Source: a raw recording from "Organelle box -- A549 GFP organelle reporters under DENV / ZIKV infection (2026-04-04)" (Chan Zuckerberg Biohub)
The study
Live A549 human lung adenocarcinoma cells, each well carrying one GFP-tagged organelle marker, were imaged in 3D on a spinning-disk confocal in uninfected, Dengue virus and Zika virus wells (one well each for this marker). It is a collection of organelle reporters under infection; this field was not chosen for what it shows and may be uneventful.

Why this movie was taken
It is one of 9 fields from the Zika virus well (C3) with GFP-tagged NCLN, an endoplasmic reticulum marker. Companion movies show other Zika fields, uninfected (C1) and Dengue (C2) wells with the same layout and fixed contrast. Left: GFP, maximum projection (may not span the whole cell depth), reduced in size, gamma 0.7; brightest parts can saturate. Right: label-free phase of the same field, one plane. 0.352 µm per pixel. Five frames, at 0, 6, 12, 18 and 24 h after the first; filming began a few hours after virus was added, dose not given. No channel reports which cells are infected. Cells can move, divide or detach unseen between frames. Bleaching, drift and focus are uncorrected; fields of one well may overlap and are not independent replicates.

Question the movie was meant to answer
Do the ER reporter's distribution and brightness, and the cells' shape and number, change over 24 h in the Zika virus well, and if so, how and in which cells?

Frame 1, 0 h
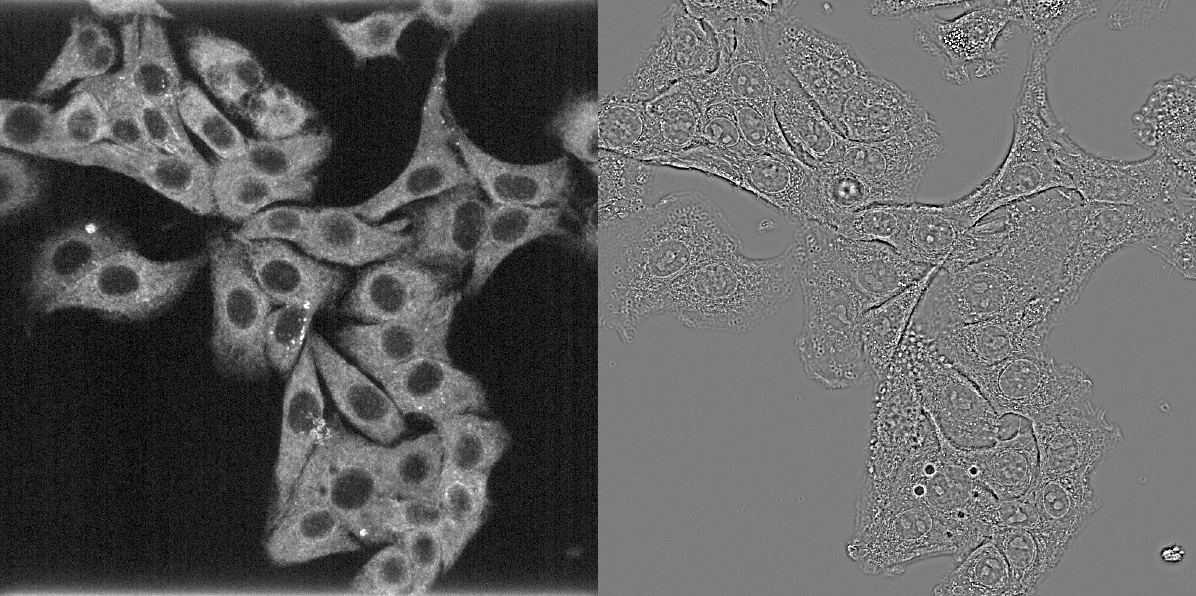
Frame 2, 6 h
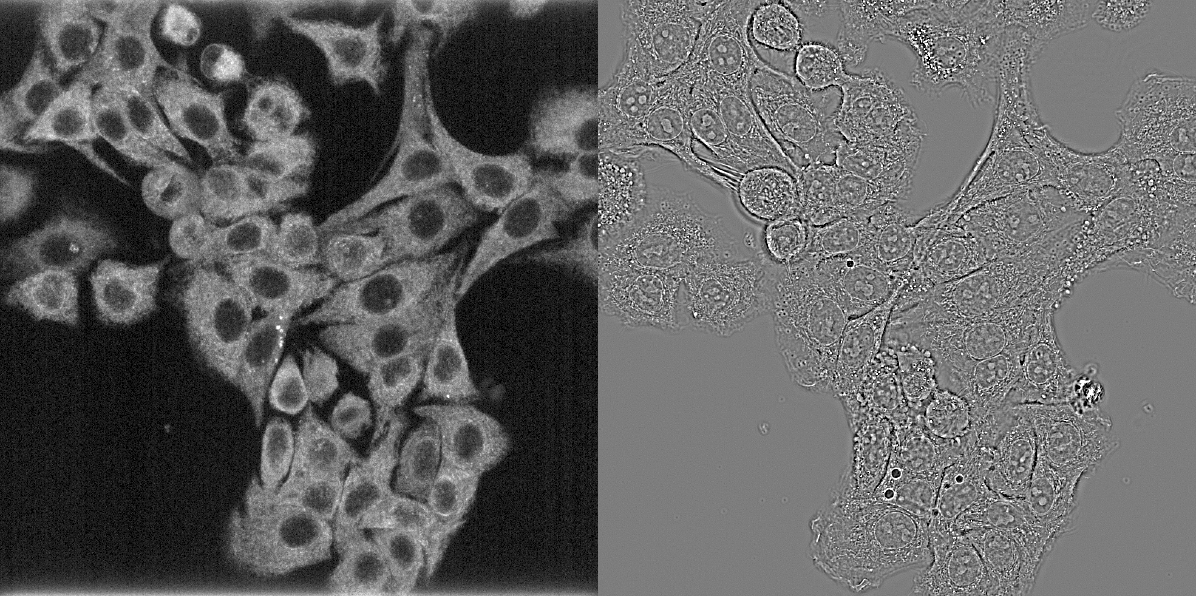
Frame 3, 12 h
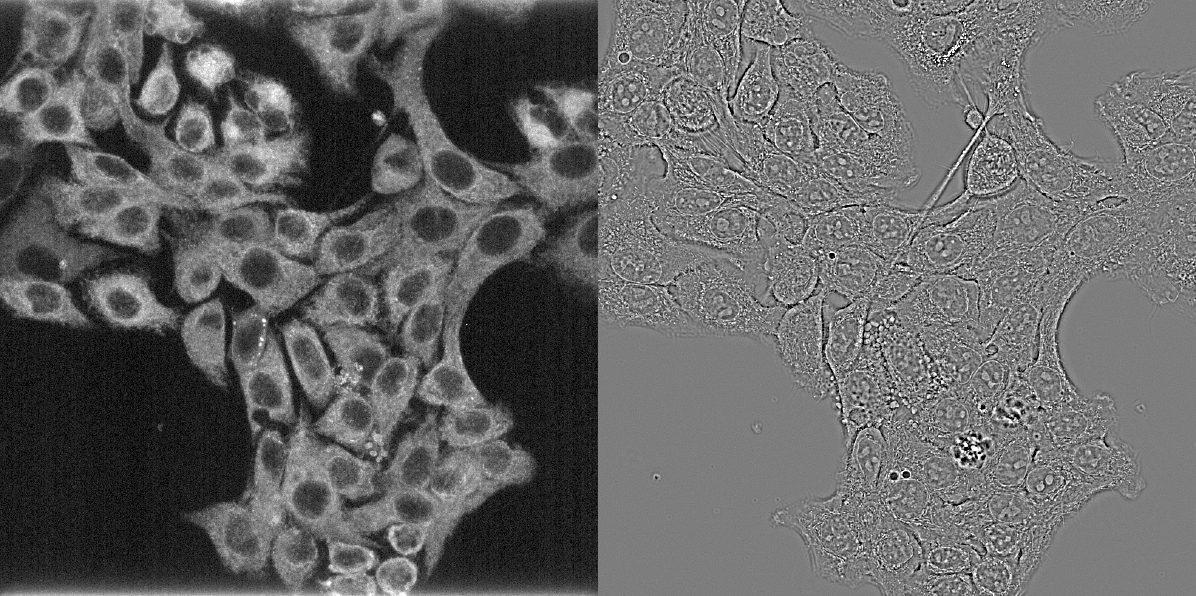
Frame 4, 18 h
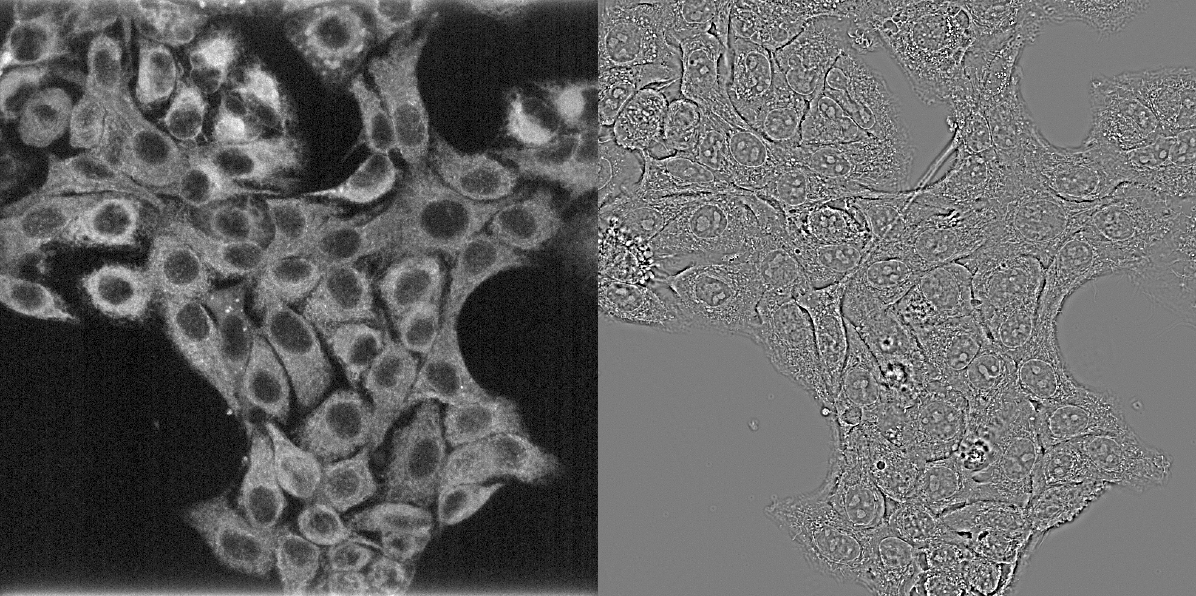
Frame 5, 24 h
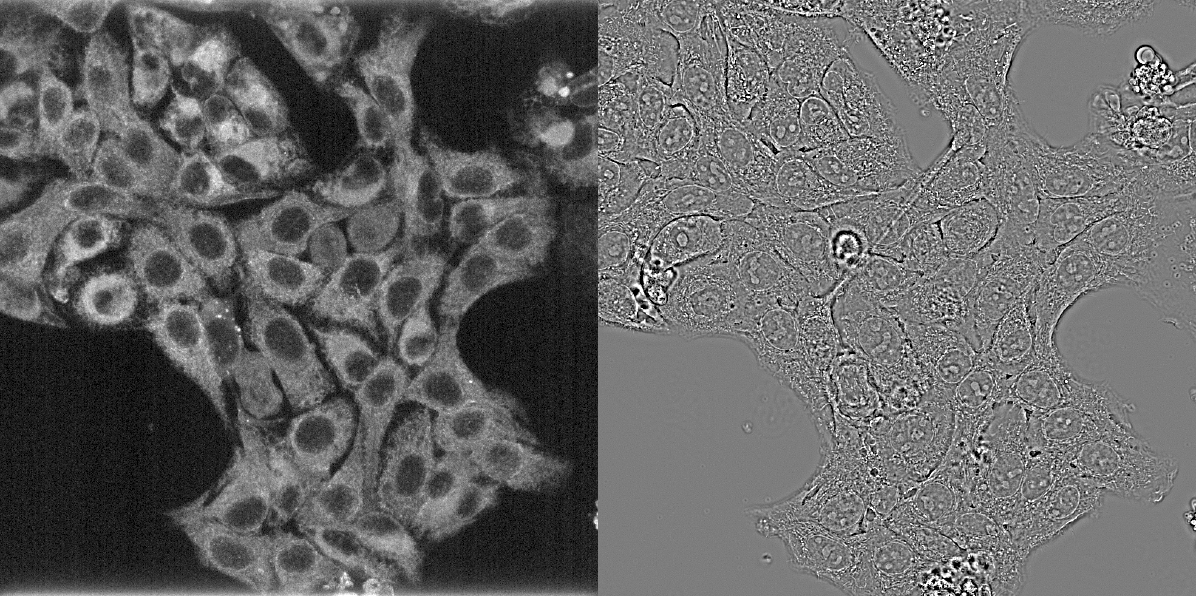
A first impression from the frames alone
The focus of ER condensation arises where a bright, gap-filled cell already sat at 0 h. Seen: at 0 h a bright cell with rounded NCLN-free gaps stands on this edge. At 6 h a rounded cell with two dark holes occupies the same place. At 12-24 h the densest one-sided NCLN masses form there. Known: ER remodelling by Zika usually takes many hours, so an altered cell a few hours after virus addition would be early. Inference: this cell may be the founder of the focus, either infected first, or already stressed or high-expressing and more permissive, passing that state to daughters or virus to neighbours. It may also be coincidence, because cells move and divide between frames.

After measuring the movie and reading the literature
Early bright cells sit where ER clumps form
In one Zika-well field, two unusually bright cells with divided dark centres already stood at the first frame where the endoplasmic reticulum later clumped most, but cells with such gaps did not consistently mark later clumps in two other Zika fields, and nothing shows that one cell started the cluster.

The tests that would show a founder cell, namely infection stain, close tracking and frames before virus, cannot be run on this movie. The one test that can be run, whether gapped cells at 0 h mark later masses, is positive in this field, weak in ZIKV_5 and negative in ZIKV_1.

Zika virus rebuilds the host endoplasmic reticulum into a dense mass beside the nucleus. The first reader proposed that in this field a cluster of such cells grew from one odd cell.

The place is right. At 0 h two cells with NCLN-free gaps stand on the outer edge of the upper island, ranking first and fourth in brightness of 36 marked cells. This edge then holds most of the dense NCLN up to 18 h (box drawn afterwards). After correcting a drift of about 36 px, shared in kind by the other movies, dense ER stays near both cells' positions at 12, 18 and 24 h (2 of 2).

Details need correction. There are two gapped cells, not one. The gaps are probably mostly nuclear lobes or small nuclei, since at 6 h they match phase outlines with nucleoli, but at 0 h phase is too unclear. A one-sided mass is already present at 6 h.

Is a gapped cell a founder? The third gapped cell here, a dim one, has no dense ER nearby at 12-24 h. In two other Zika fields, 6 of 9 gapped cells had more dense ER nearby than the typical cell at 12 h and 4 of 9 at 18 h, close to chance. Brightness alone at 0 h also goes with later dense ER in this field, so part of the link may be carried-over reporter level or cell thickness, which a maximum projection exaggerates. An uninfected bright cell with holes kept its look for 24 h among ordinary neighbours. A second focus arises at the right edge.

The masses themselves look viral: dense blobs rise in 4 of 4 Zika movies and not clearly in 2 uninfected ones, though these are single wells and one uninfected cell looked one-sided. They are also known: PMC10754076 describes perinuclear ER concentration rising from 16 h, and PMC7708840 a dense crescent overlapping dsRNA.

Best account: a few already bright edge cells, perhaps infected early, underwent ordinary ER concentration. Place and brightness are seen; infection, descent and cause are untested. No source paper exists, and my searches returned no report of such a predictor.

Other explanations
1. Single founder passing state to daughters or virus to neighbours (about 8%). FOR: location persists; two bright rounded cells at 6 h might be sisters. AGAINST: two bright gapped cells already at 0 h; another focus elsewhere; no lineage.
2. High reporter level or thick compact edge cells crossing an intensity threshold (about 22%, and probably contributing). FOR: 0 h brightness correlates with later dense ER in the main field and at 6-12 h in ZIKV_1 and uninfected_3; uninfected wells have as much dense area at 0 h (5.4-5.6% of foreground against 0.9-5.2% in Zika fields); uninfected_3's brightest cell has holes and stays bright for 24 h with ordinary neighbours. AGAINST: no such correlation in ZIKV_5; masses here become compact, one-sided and sit beside bent nuclei; blob number rises in Zika movies, not clearly in uninfected ones. One uninfected cell at 24 h does look one-sided.
3. Coincidence of cells moving in or dividing at the same place (about 10%). FOR: 6 h gaps, post hoc choice of place. AGAINST: drift-corrected persistence.
Multilobed nuclei as ordinary A549 variation is compatible with all of these.

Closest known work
NEAREST: PMC10754076 (opened, passages). Zika and Dengue concentrate host ER into large bright perinuclear compartments; >80% of Zika-infected cells have them at 32 hpi, with a rise from 16 hpi; live SIM in HeLa. Same: dense perinuclear ER forming over hours. Differs: A549 and NCLN here, no viral stain. LEFT AS NEW: only the unproven idea that a cell's look at the start predicts where a focus forms; the passages read do not address it.
PMC7708840 (opened, passages): intensely labelled crescent of central ER overlapping dsRNA in U87 cells. Same: one-sided dense ER. Differs: super-resolution; no foci in passages read.
PMC9640912 (opened, passages): live ER and infection reporter for Dengue in U2OS, single-cell timing. Differs: Dengue, and has the infection reporter missing here.
PMC10766649 (opened, passages): ZIKV in A549, replication organelles by TEM at 24 h, MOI 3. Same cells and virus; no prior-state test in passages read.
PMC5180086 (not opened, abstract): mitosis abnormalities in neural progenitors; a lead only for odd nuclei.

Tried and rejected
TESTS NEEDED THAT CANNOT BE RUN: infection stain, lineage at 10-15 min, pre-infection frames.
PREDICTION TEST (a check uncorrected; a check drift-corrected): dense pixels within 50 px of gapped cells against all marked cells. Main p=0.006-0.014 (field picked after the result; third gapped cell fails). ZIKV_1 p=0.30, 0.75, 0.73, 0.36 at 6-24 h. ZIKV_5 p=0.45, 0.016, 0.045, 0.41. Uninfected_8 (1 gapped cell) p=0.10-0.50; uninfected_3 (2 cells) p=0.08-0.32, though its 0 h value was p=0.037. Marking not blind, neighbours not independent, no multiplicity correction.
ARTEFACTS: saturation <=0.033% of box pixels and repeated frames (r 0.56-0.61) rejected. The maximum projection can make a thick, rounded or overlapping cell look dense and can hide or create nuclear gaps; it could account for part of the brightness at 0-6 h, and cannot be excluded without z-stacks. Gamma was inverted before measuring. The 1.6x threshold is relative to each frame's median, which fell 0.313 to 0.282, slightly favouring late masses. Focus change is not excluded (phase sharpness 5728 to 8382). Background phase registration gave unstable shifts (one 77 px) and was not used for drift.
Dense-area fraction alone is not specific to infection. Dengue movies not opened.

